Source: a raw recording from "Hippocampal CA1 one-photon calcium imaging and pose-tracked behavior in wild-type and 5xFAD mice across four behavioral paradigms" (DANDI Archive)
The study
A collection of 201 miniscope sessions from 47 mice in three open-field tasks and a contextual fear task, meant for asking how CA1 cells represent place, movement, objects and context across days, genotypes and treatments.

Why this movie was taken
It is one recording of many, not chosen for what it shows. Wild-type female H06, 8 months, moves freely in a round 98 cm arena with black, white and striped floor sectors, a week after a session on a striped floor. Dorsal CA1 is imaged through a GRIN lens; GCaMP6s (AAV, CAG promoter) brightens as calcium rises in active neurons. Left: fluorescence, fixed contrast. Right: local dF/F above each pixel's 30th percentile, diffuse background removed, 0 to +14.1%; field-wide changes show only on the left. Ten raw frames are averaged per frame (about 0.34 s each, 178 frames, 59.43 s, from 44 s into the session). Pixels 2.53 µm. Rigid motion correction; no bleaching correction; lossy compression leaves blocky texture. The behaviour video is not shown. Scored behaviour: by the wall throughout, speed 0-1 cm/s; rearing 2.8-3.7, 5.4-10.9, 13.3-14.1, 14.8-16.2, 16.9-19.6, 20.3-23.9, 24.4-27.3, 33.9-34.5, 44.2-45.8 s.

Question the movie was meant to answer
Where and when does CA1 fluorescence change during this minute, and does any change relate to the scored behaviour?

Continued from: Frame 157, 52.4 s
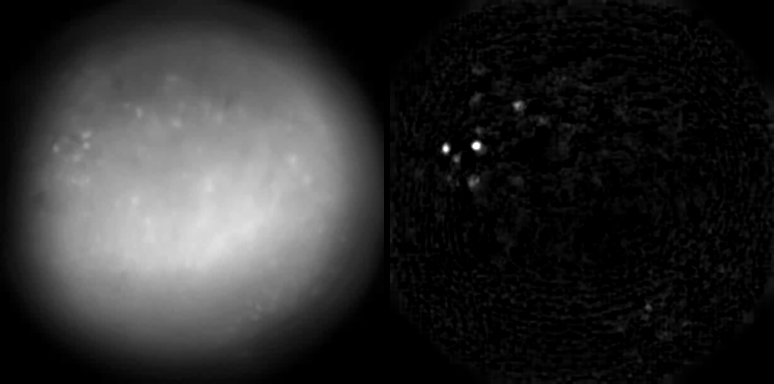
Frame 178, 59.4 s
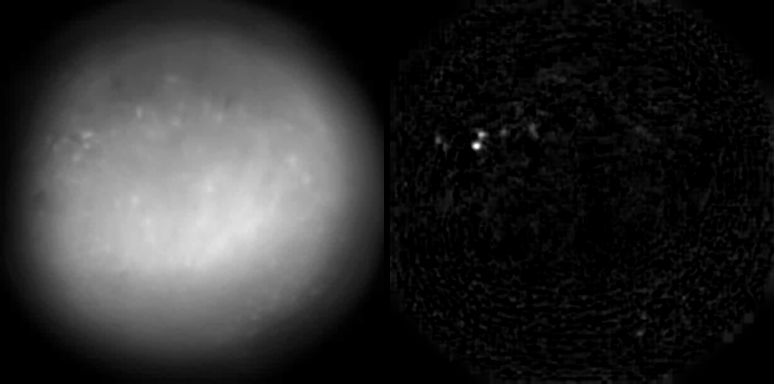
CA1 activity thins to a few cells, then the upper edge soma fires again as the clip ends, with no rear scored. The outer soma looks dimmer from 53.7 s and is nearly gone by 58.4 s. The inner soma looks bright to 55.7 s and is clearly weaker by 57.1 s; beneath the display ceiling both have been decaying since about 49 s, halving in four to five seconds, so slow decay of one large calcium load explains most of the long signal. At 58.8 s the inner soma jumps again in place, and a neighbour beside it, faint at 58.4 s, jumps with it, so the soma does not clearly lead.

Elsewhere, a band source jumps at 54.1 s and mostly decays by 55.7 s. It lies slightly to one side of the strong band cell's position and has a halo, so it is probably another, out-of-focus cell, though a focus shift could displace the same one. The outermost edge cell rises at 54.4-54.7 s. A compact cell inward of the soma appears at 57.8 s and is fading by 59.4 s.

Across the minute, activity is sparse, recurs in the edge group, and often comes up in several sources together, with or without rearing. Onsets are only slightly more frequent just after rears begin, no more than chance allows. This clip therefore shows no consistent rearing response, though it cannot exclude a weak or cell-specific one.

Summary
Dorsal CA1 pyramidal cells receive CA3 and entorhinal drive and are restrained by interneurons. Their spikes admit calcium, which GCaMP6s reports as a fast rise and multi-second decay. In this mouse, almost still by the wall, activity stayed sparse and passed among small sets of cells, mainly an edge group and a band toward the centre.

Some 15-25 sources were active at the start and faded as the whole field dimmed about 10% by 5 s. Several sources then rose together at about 6.0 s, early in the long rear. The edge group fired strongly at 13.8-15.1 s, and a band cell burst at 21.2 s. Edge and band sources rose together at 27.9-28.5 s, the largest shared rise. After weaker rises near 32-34 s and a lull to 37.6 s, one edge cell fired at 37.9 s and several cells together at 41.0-41.6 s. Whole-field glow then climbed about 13% to a peak near 47 s as the edge group fired again (47.0-48.3 s). Activity then thinned until one edge soma brightened again at 58.8 s.

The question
The movie answers where and when clearly, and the behavioural link only partly. Local changes concentrate in the edge group and band, with weaker sources elsewhere. Raw fluorescence also changes field-wide, slowly but substantially: high at the start, down about 8% at 15-18 s, and up and down by about 13% between 42.7 and 52.4 s. These swings are as large as many local signals. Recovery at 47 s argues against bleaching alone.

Rearing shows no consistent relation. Mean glow is the same in and out of rears, and the 47 s rise began before the 44.2 s rear. Shared local rises came early in a rear (6.0 s), around the start of another (14.4 s), after one (27.9 s) and with none scored (0.7, 32, 41.3, 48 s). Slightly more onsets fall in the first second of rears than expected, but not beyond chance by most counts. Nine rears, slow GCaMP6s and possible focus change prevent excluding a weak or cell-specific link.

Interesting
First, onsets clustered: seven or more sources rose within about a second far more often than when each source's timing was shuffled. This could mean shared input or ripple-related bursts; leaders and members varied. I am fairly sure of the clustering, unsure of its cause. Test with full-rate traces, non-rigid registration and a field potential.

Second, field-wide glow rose without locomotion near 47 s. In three other clips of this dataset, one from this mouse, glow tracked running speed. Arousal-linked neuropil activity is my guess, since CA1 firing varies with arousal in immobile mice (PMC13400744), but blood absorption or focus is possible. Test with pupil or face video and a calcium-insensitive reference.

Third, some signals lasted unusually long. The band cell was at the display ceiling for about ten seconds because it fired again near 31 s, then halved in about eight seconds. One edge soma decayed smoothly, halving in about five. Tapering spikes, high indicator expression, or an interneuron labelled through CAG could each contribute. My confidence is moderate. Test with deconvolution and cell-type labelling.

